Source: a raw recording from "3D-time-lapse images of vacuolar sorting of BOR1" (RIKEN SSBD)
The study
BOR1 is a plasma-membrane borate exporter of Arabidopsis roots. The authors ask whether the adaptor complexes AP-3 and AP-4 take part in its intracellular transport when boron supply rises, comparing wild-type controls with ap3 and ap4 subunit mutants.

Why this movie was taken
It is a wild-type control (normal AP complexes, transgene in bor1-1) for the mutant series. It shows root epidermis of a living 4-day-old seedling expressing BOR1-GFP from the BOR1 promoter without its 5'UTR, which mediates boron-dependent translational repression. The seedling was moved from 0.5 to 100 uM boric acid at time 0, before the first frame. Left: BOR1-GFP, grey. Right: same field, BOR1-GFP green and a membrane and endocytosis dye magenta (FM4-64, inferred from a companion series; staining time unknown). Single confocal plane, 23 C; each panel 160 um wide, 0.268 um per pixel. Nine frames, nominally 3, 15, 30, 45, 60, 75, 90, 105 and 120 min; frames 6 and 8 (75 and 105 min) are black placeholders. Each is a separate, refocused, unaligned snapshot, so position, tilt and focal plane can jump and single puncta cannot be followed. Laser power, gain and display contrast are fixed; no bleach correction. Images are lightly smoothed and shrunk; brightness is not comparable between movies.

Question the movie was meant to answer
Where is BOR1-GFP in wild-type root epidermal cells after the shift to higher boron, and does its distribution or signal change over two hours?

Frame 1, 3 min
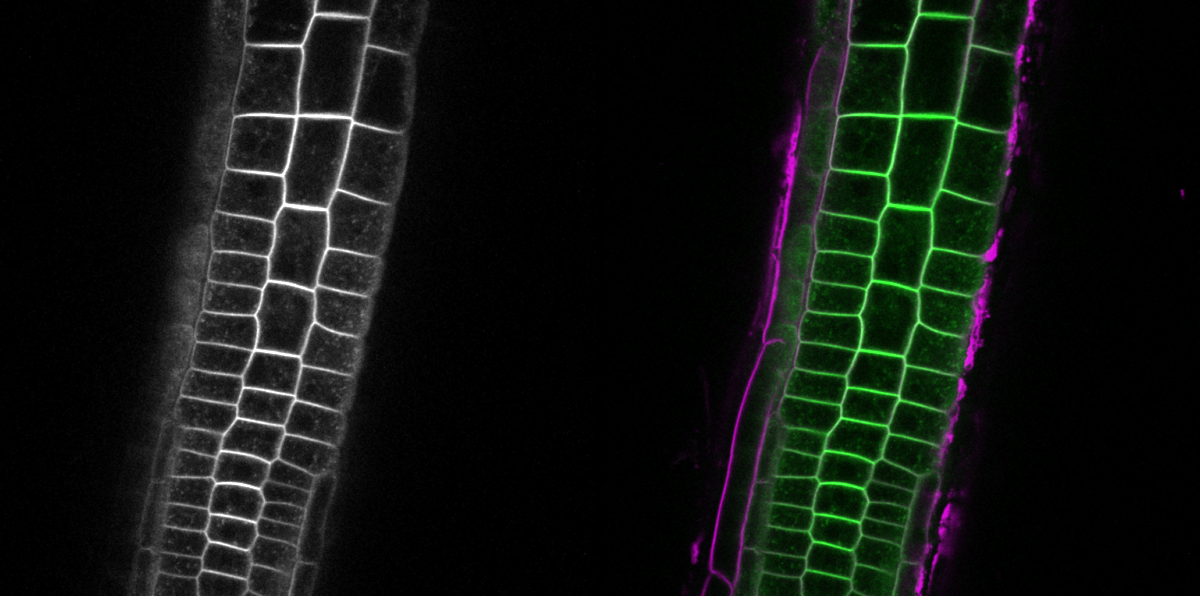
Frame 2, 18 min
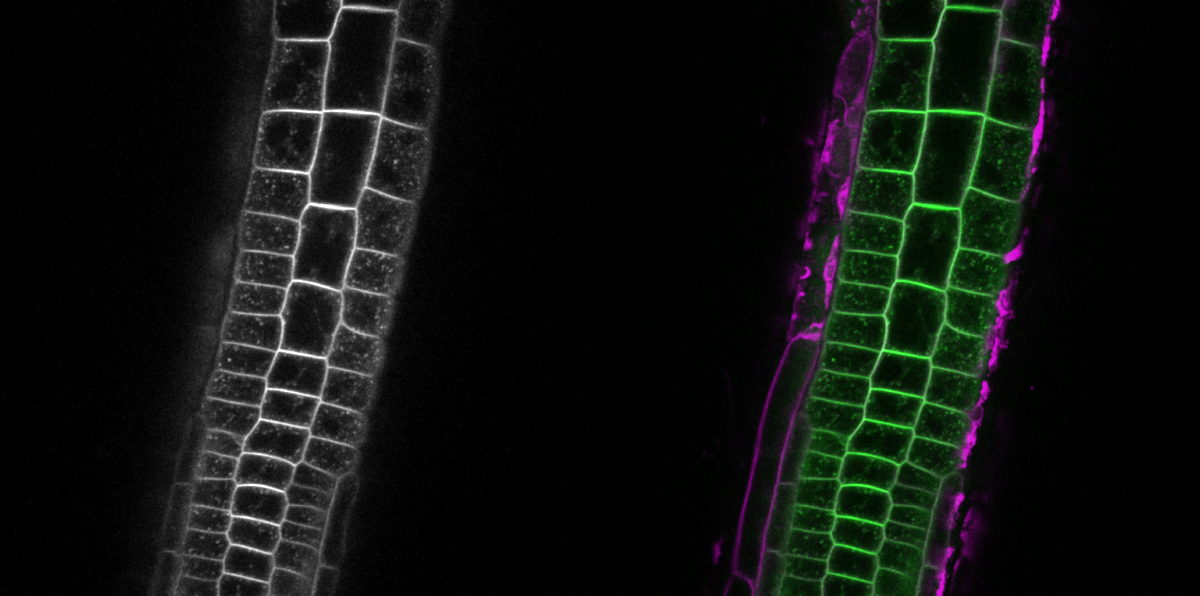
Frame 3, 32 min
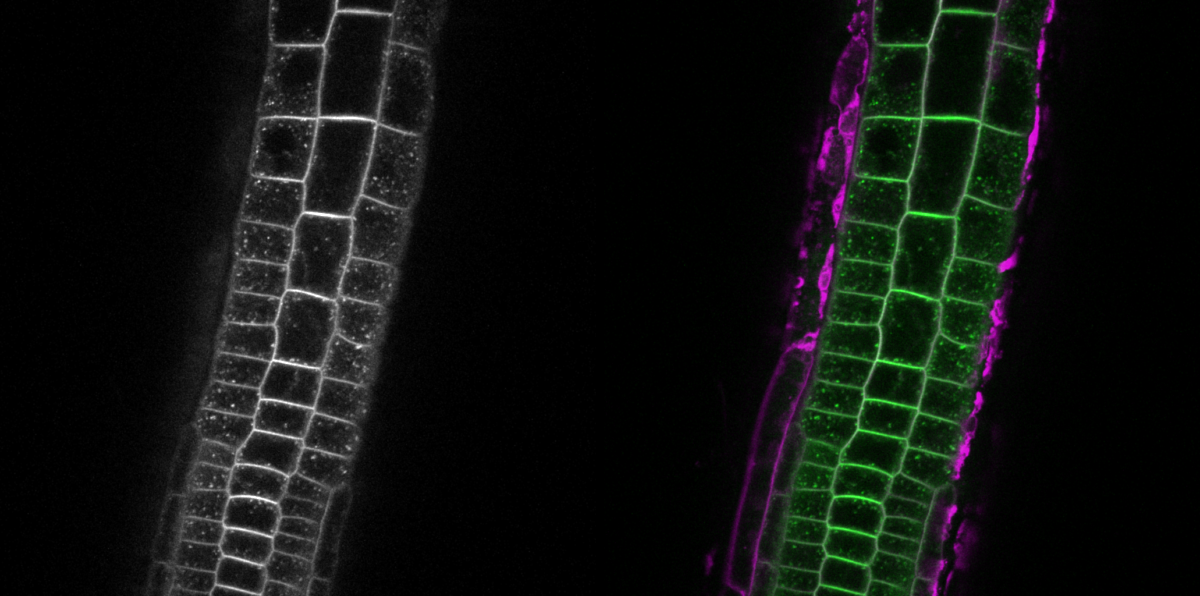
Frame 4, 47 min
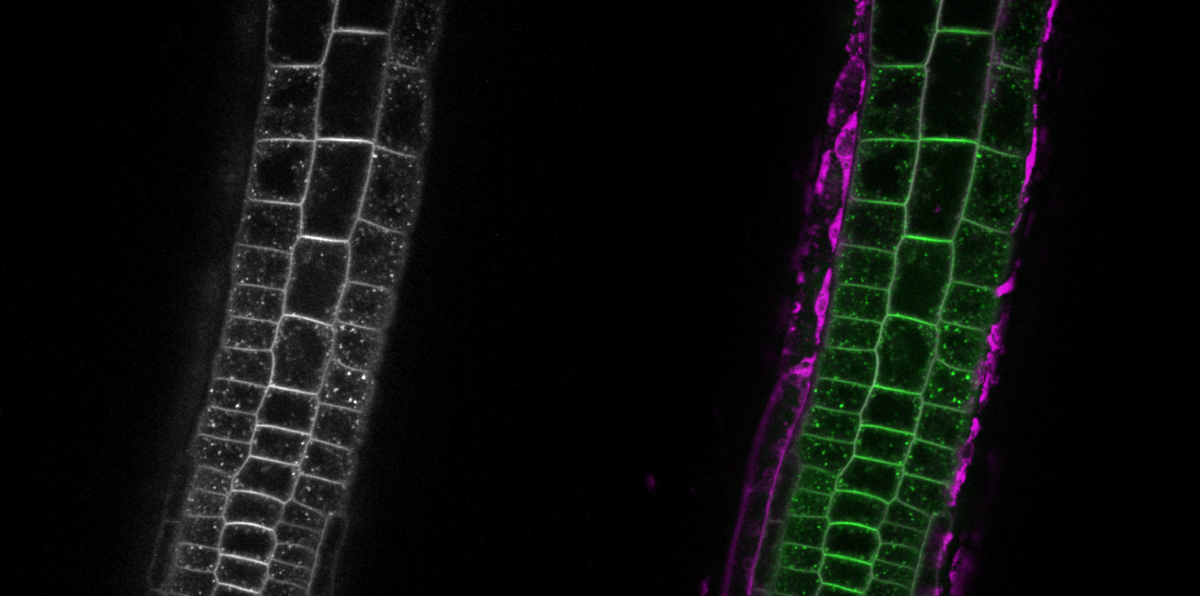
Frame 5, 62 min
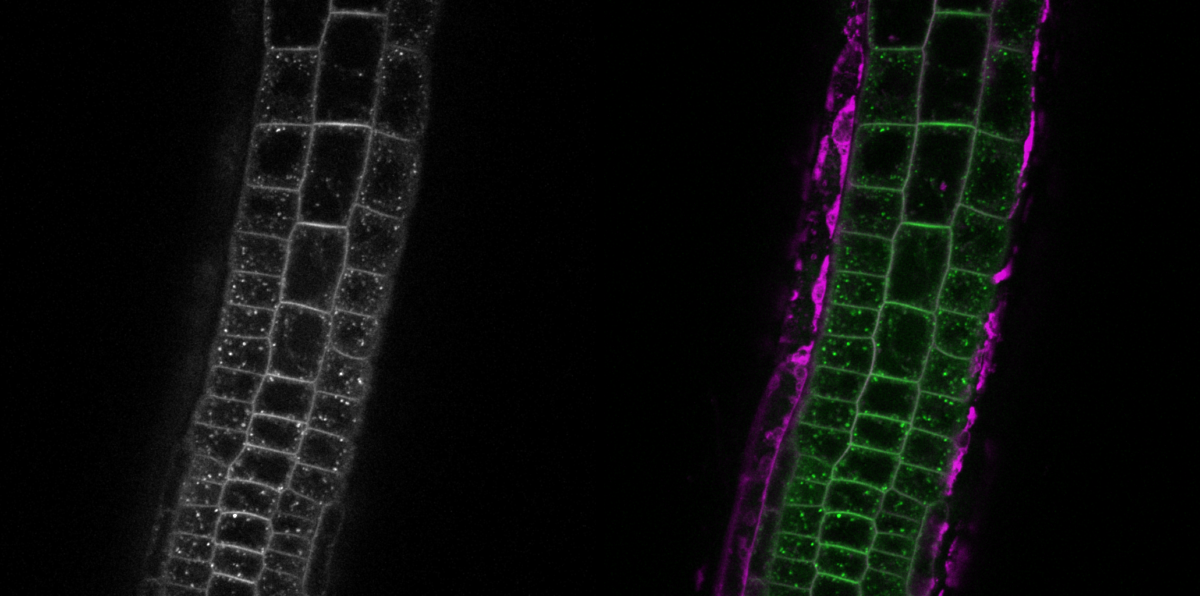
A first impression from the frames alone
Longer cells reach their punctate plateau and empty earlier, reversing the root's BOR1 gradient. Frames: longer flanking cells have many bright puncta by 32 min and only faint ones at 91 min. Short cells have their brightest puncta at 47 to 62 min, still hold some at 91 min, and keep more BOR1-GFP at 120 min. The 3 min gradient, stronger shootward, is therefore reversed. Uniform bleaching cannot reverse a gradient. Developmental differences in endosome-to-vacuole transfer, in replacement synthesis or in boron uptake could do it (inference). Root tilt between snapshots and differing cytoplasmic volume are rivals.

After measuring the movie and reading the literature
Elongating root cells lose boron exporter faster
In one wild-type root given more boron, the longer cells leaving the growing tip lost their fluorescent boron exporter up to about twice as fast as short cells near the tip, so their membranes began brighter and ended dimmer; why is untested.

The tests that would settle the cause are missing: no synthesis inhibitor, no endosome markers or z-stacks, no measure of boron arrival, no unshifted control and no second wild-type root. What follows is a description of one root with an inferred cause.

When boron rises, Arabidopsis root cells remove the borate exporter BOR1 from the plasma membrane and degrade it in the vacuole. The first reader saw longer cells finish earlier than short meristem cells, so that the brightness gradient flipped. I warped each snapshot onto the first, segmented 40 cells and followed them.

Faster loss shootward is solid in this root. In 144 of 144 flank pairs the cell from the shootward half kept the smaller share of its wall signal; in the central file, 16 of 16. Loss rate tracks position in all three files (rho -0.88 to -0.96), from 1.11 to 0.50 per hour along the flanks. The reversal is narrower: it holds for wall signal in 130 of 144 pooled flank pairs, left 36 of 36 and right 24 of 36, but for whole-cell signal in only 12 of 36 on the right and 0 of 16 centrally. Puncta peak by 32 min in 5 of 7 long cells and 3 of 20 others. However, 6 of 11 short cells have also nearly emptied by 91 min, against the first reader's wording.

Could the imaging have made this? These are single planes, smoothed, 8-bit and gamma-scaled. Gamma and offset changes leave every sign intact. Growth dilution is small. Dividing by the dye weakens the rate trend to -0.65 to -0.82 and removes the left starting gradient, so tilt or depth may contribute, although that dye is contaminated there.

The best inference is faster membrane-to-vacuole transport as cells begin to elongate, as published for FM4-64 and BRI1-GFP (PMC9187339). New would be the cargo, the boron trigger and the per-cell time course. Two rivals remain open. Synthesis may be stronger near the tip, since the transgene lacks the boron-repressed leader. Boron may arrive later there: a pure delay fits as well as a slower rate in the left and central tip-ward cells, and is clearly worse only on the right.

Repeatability is limited. The ap3b-1 movie agrees from a 3-min baseline, but that baseline is compromised by refocusing; from 18 min it agrees in one file of three. The source paper was not found, and BOR1 papers that I opened give no decay by position in the passages read. I rate this a real single-root effect, largely anticipated by known developmental trafficking.

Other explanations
(a) Stronger replacement synthesis near the tip, about 20% as main cause: tip-ward signal is flat for 30 min (0.99-1.03 of start) and the transgene lacks the boron-repressed 5'UTR. Does not by itself predict earlier puncta peaks. Untested.
(b) Later or lower boron arrival near the tip, about 20%: root-cap cells flank the tip-ward cells, and a pure delay fits left and central tip-ward cells as well as a rate change. Against: right flank, and rate differences that persist at 62-91 min. Not excluded.
(c) Tilt, focus or optical depth, about 8% as main cause: dye-normalising reduces the effect and removes the left starting gradient, so some contribution is likely. Against: monotonic change over seven refocused images, sharp walls, and rate trend surviving dye-normalisation in all three files.
(d) Bleaching, under 2%: frame-wide, cannot reverse rank order (inference).
(e) Growth dilution: 16% against 5% axial stretch, minor.
(f) Vacuole and cytoplasm proportions: affect puncta density and whole-cell means, not the wall signal relative to its own start.

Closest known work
Nearest, opened: PMC9187339. Same root epidermis; FM4-64 and BRI1-GFP delivery from plasma membrane towards the vacuole is enhanced from meristem to elongation. Left as new: the cargo BOR1, the boron trigger, cell-by-cell loss curves and the wall-gradient reversal.
PMC8136889 (opened): same cargo and shift; 19.3% of root-tip BOR1-GFP left after 3 h; passages read give pooled or membrane values, none by position.
PMC4737877 (opened): BOR1-GFP-HPT falls to 20-23% after 3 h; no positional rate in passages read.
PMC4513926 (opened): PIN2 turnover differs between trichoblast and atrichoblast files; a file effect, not axial.
PMC3630207 (opened): PIN2-Dendra2 turnover in meristem epidermis; no zone comparison in passages read.
PMC7997971 (opened): AP-4 in a vacuolar-trafficking TGN zone; no BOR1 gradient in passages read.
PMC1189310 (Takano 2005, original BOR1 degradation paper): could not be opened, so a positional remark there is not excluded.

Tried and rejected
Pure delay: worse pooled but not when split by file, so no longer rejected. Brightness driving rate: position-rate partial stays -0.92. Gamma and offset: no sign change, replacing a placeholder print in a check. Whole-cell gradient reversal: rejected for the right and central files (12/36, 0/16). Consistent repeat in ap3b-1: rejected beyond one file. Registration of frame 4 fails locally at the bottom of the central file; those tipmost values lie outside the 120-min cell counts where tracking was lost, but could affect 47-min central tip-ward values.

